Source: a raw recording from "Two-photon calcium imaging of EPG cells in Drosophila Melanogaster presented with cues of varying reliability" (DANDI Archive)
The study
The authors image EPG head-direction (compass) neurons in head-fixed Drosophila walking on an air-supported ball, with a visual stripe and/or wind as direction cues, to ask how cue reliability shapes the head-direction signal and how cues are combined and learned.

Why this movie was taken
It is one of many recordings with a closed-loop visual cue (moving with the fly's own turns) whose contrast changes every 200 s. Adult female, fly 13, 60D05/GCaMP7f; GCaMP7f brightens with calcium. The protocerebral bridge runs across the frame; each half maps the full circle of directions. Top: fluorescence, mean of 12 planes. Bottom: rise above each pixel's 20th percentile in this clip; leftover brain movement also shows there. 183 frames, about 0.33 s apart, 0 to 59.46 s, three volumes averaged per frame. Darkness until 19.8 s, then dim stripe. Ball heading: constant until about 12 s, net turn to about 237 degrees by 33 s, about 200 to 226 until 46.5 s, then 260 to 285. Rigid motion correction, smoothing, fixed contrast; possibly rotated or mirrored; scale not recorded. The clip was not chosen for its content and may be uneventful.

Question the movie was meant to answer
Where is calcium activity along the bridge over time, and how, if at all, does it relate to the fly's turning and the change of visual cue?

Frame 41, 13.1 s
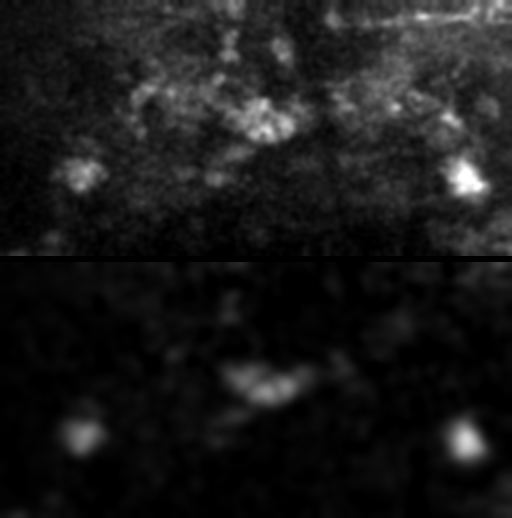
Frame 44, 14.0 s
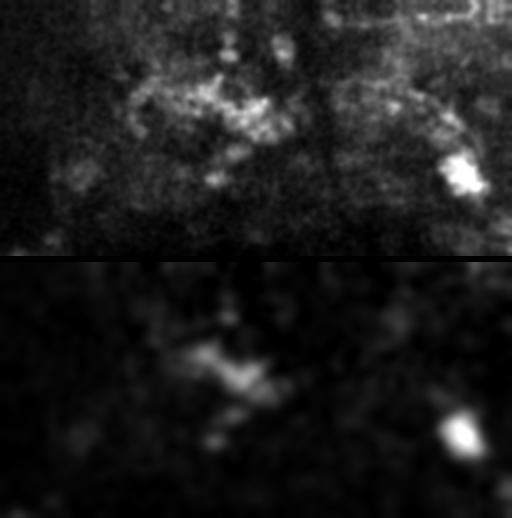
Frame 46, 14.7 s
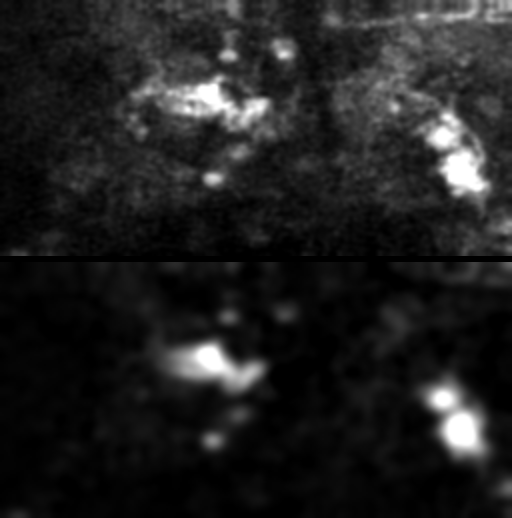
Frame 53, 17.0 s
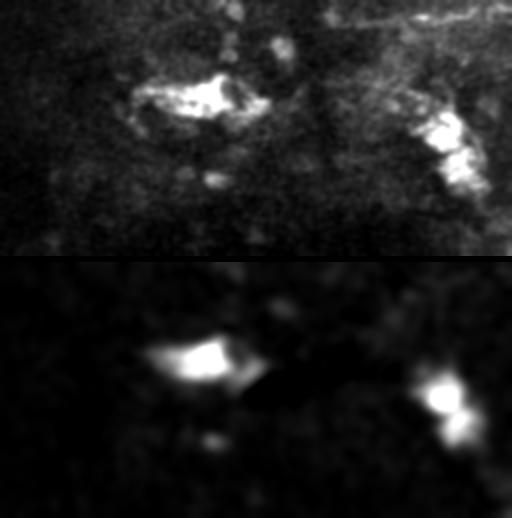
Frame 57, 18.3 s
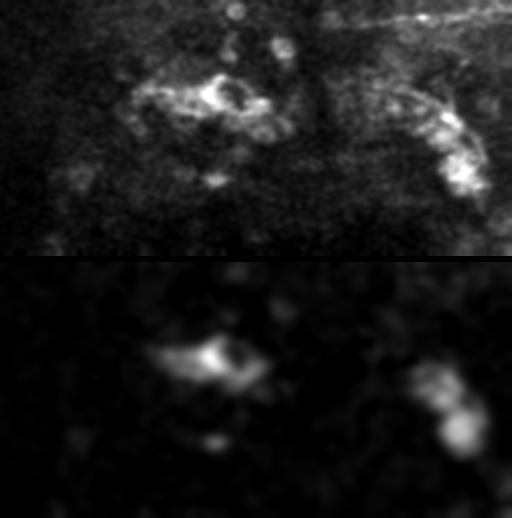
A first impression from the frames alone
The excess movement may be a direction-dependent ratchet: advances overshoot the turn while backward slips roughly match the counter-turn. From the notes' estimates, forward episodes moved the bump clearly more than the fly (about 150 degrees for a peak of 66 at 12-17 s, 75 for 28 at 40-45 s, 95 for 77 at 47-51 s). Counter-turns near 34 and 51.9 s moved it about as much or less, and one near 47 s moved it somewhat more. Inference: unequal gain for the two turn directions, for example unequal left and right PEN drive, would accumulate net forward displacement. This differs from a uniformly high gain and predicts offset drift whenever the fly turns both ways.

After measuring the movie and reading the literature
Compass overshoots fly's turns; one-way ratchet unproven
In one minute from one fly, the brain's compass signal moved about 490 degrees while the fly turned a net 274, but only three clear reverse turns were available, too few to show that it responds differently to the two turn directions, and five other flies share no common bias.

The deciding tests could not be run: PEN neurons were not imaged, and the clip holds one minute with heading every 1.5 s. What follows concerns one fly, with five others as comparison.

EPG compass neurons hold a bump of activity that should move one degree for every degree the fly turns. I decoded the paired bumps along the bridge. The bump stays put for 12 s of darkness, then advances about 490 degrees by 57 s while the fly turns a net 274. It moved further than the fly in 5 of 5 advances. In the three clear counter-turns it moved clearly less in one (-16 for -33) and about as much in two (-20 for -18, -13 for -14). The reader's contrast is therefore present, though it rests on three counter-turns.

Whether it is a ratchet is unproven. Separate gains are 1.19 and 0.50. Some results favour a difference: the bootstrap interval excludes zero in five of six decodings, and two thirds of the excess falls in clear forward steps. Others do not: permutation gives p about 0.3 and sign-flipping 0.15, a single gain fits as well as two, and allowing a constant drift brings the gains to 0.99 and 0.82. About 70 of 245 degrees of excess comes from one dark turn. At 17.6-19 s the bump slips back 69 degrees with almost no recorded counter-turn, visible in frames 57-60, though a fast turn between samples could hide there. Power was only 40% for a difference of this size, so the ratchet is not refuted.

In the other flies, two lean the same way, two the opposite way and one is equal; a bias shared by all six has p 0.45. Flies do differ from one another more than a symmetric null allows (p 0.005, driven by flies 4 and 7), which leaves individual side biases possible.

Averaging over planes and volumes is unlikely to create the overshoot, because the two halves of the bridge agree; it could blur brief slips, and the bump dims during two of the three counter-turns.

The simplest account, inferred and not tested, is imprecise integration with no cue or a barely visible one, in a fly turning mostly one way. A pull by the stripe toward a remembered offset is also possible. The source paper reports low heading accuracy in these conditions. The nearest paper opened, PMC9286743, already predicts side bias differing between animals; only its measurement in flies would be new. Fitting both gains over the full 20-minute sessions would settle it.

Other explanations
1. Direction-dependent gain in this fly (ratchet). For: point estimate in that direction in 6 of 6 decodings; bootstrap interval; heterogeneity across flies. Against: permutation and sign-flip tests not significant; only 3 clear counter-turns, 1 clearly under-followed; the 69 deg slip at 17.6-19 s exceeds any recorded counter-turn; nearly equal gains with a drift term. About 15%. Unequal PEN drive as its cause is untested.

2. Uniformly high gain. For: 1.39 over advances, about 1 in 2 of 3 counter-turns. Against: after 19.8 s the 1.5 s fit gives g+ 0.95; gain varies from 0.4 to over 2 between steps. Part of the best explanation.

3. Dim stripe pulling the bump to a previously learned offset. For: 190 of 240 deg came after cue onset, with a near plateau at 51-57 s. Against: it began in darkness; earlier stripe blocks are not in the clip. About 8%, not testable here.

4. Decoding or dimming artefact in the backward estimates. For: amplitude falls in 2 of 3 counter-turns. Against: decoders and halves agree. About 5%; it cannot make the full excess.

5. Ball-tracking scale error. Direction-independent, so no ratchet; a scale error in this fly cannot be excluded. About 2%.

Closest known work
PMC9286743 (opened by keyword passages): nearest. Same: noisy or imperfectly symmetric connectivity makes the bump favour one direction, and different animals are expected to show different degrees and directions of side bias. Differs: a model, without measured left and right gains in flies. What is left as new would be that measurement, which this clip cannot supply.

PMC5440168 (opened by passages): Same: left and right P-EN populations push the EPG bump, which drifts from heading in darkness. Differs: no per-direction EPG gain in the passages read.

PMC12321575 (opened, source): unstable offset with weak cues, not split by turn direction in the passages read.

PMC4704792 (I believe Seelig and Jayaraman 2015): not in the open collection, not read.

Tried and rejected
- Six decodings: same pattern, so not a decoding choice.
- Lags 0-0.6 s and dropping 33-34.5 s: g- stays 0.34-0.59, so the estimate does not rest on that interval, but it is noisy.
- Windows of 3 and 4.5 s: g- of -0.2 and -8.3, unstable because counter-turning is scarce.
- Power: injected differences of 0.35, 0.7, 1.0 and 1.5 detected in 23%, 40%, 63% and 91% of runs; zero difference in 8%. A ratchet of the observed size (0.68) would usually be missed.
- Positive controls: fly 7 follows its net turn (excess 58 deg) but not its 190 deg of counter-turns (bump +36); fly 8 follows counter-turns (-735 for -651).
- Amplitude-matched synthetic slips: recovered, but largely by construction, so given little weight.
- Unilateral PEN drive: PEN not imaged, not testable.

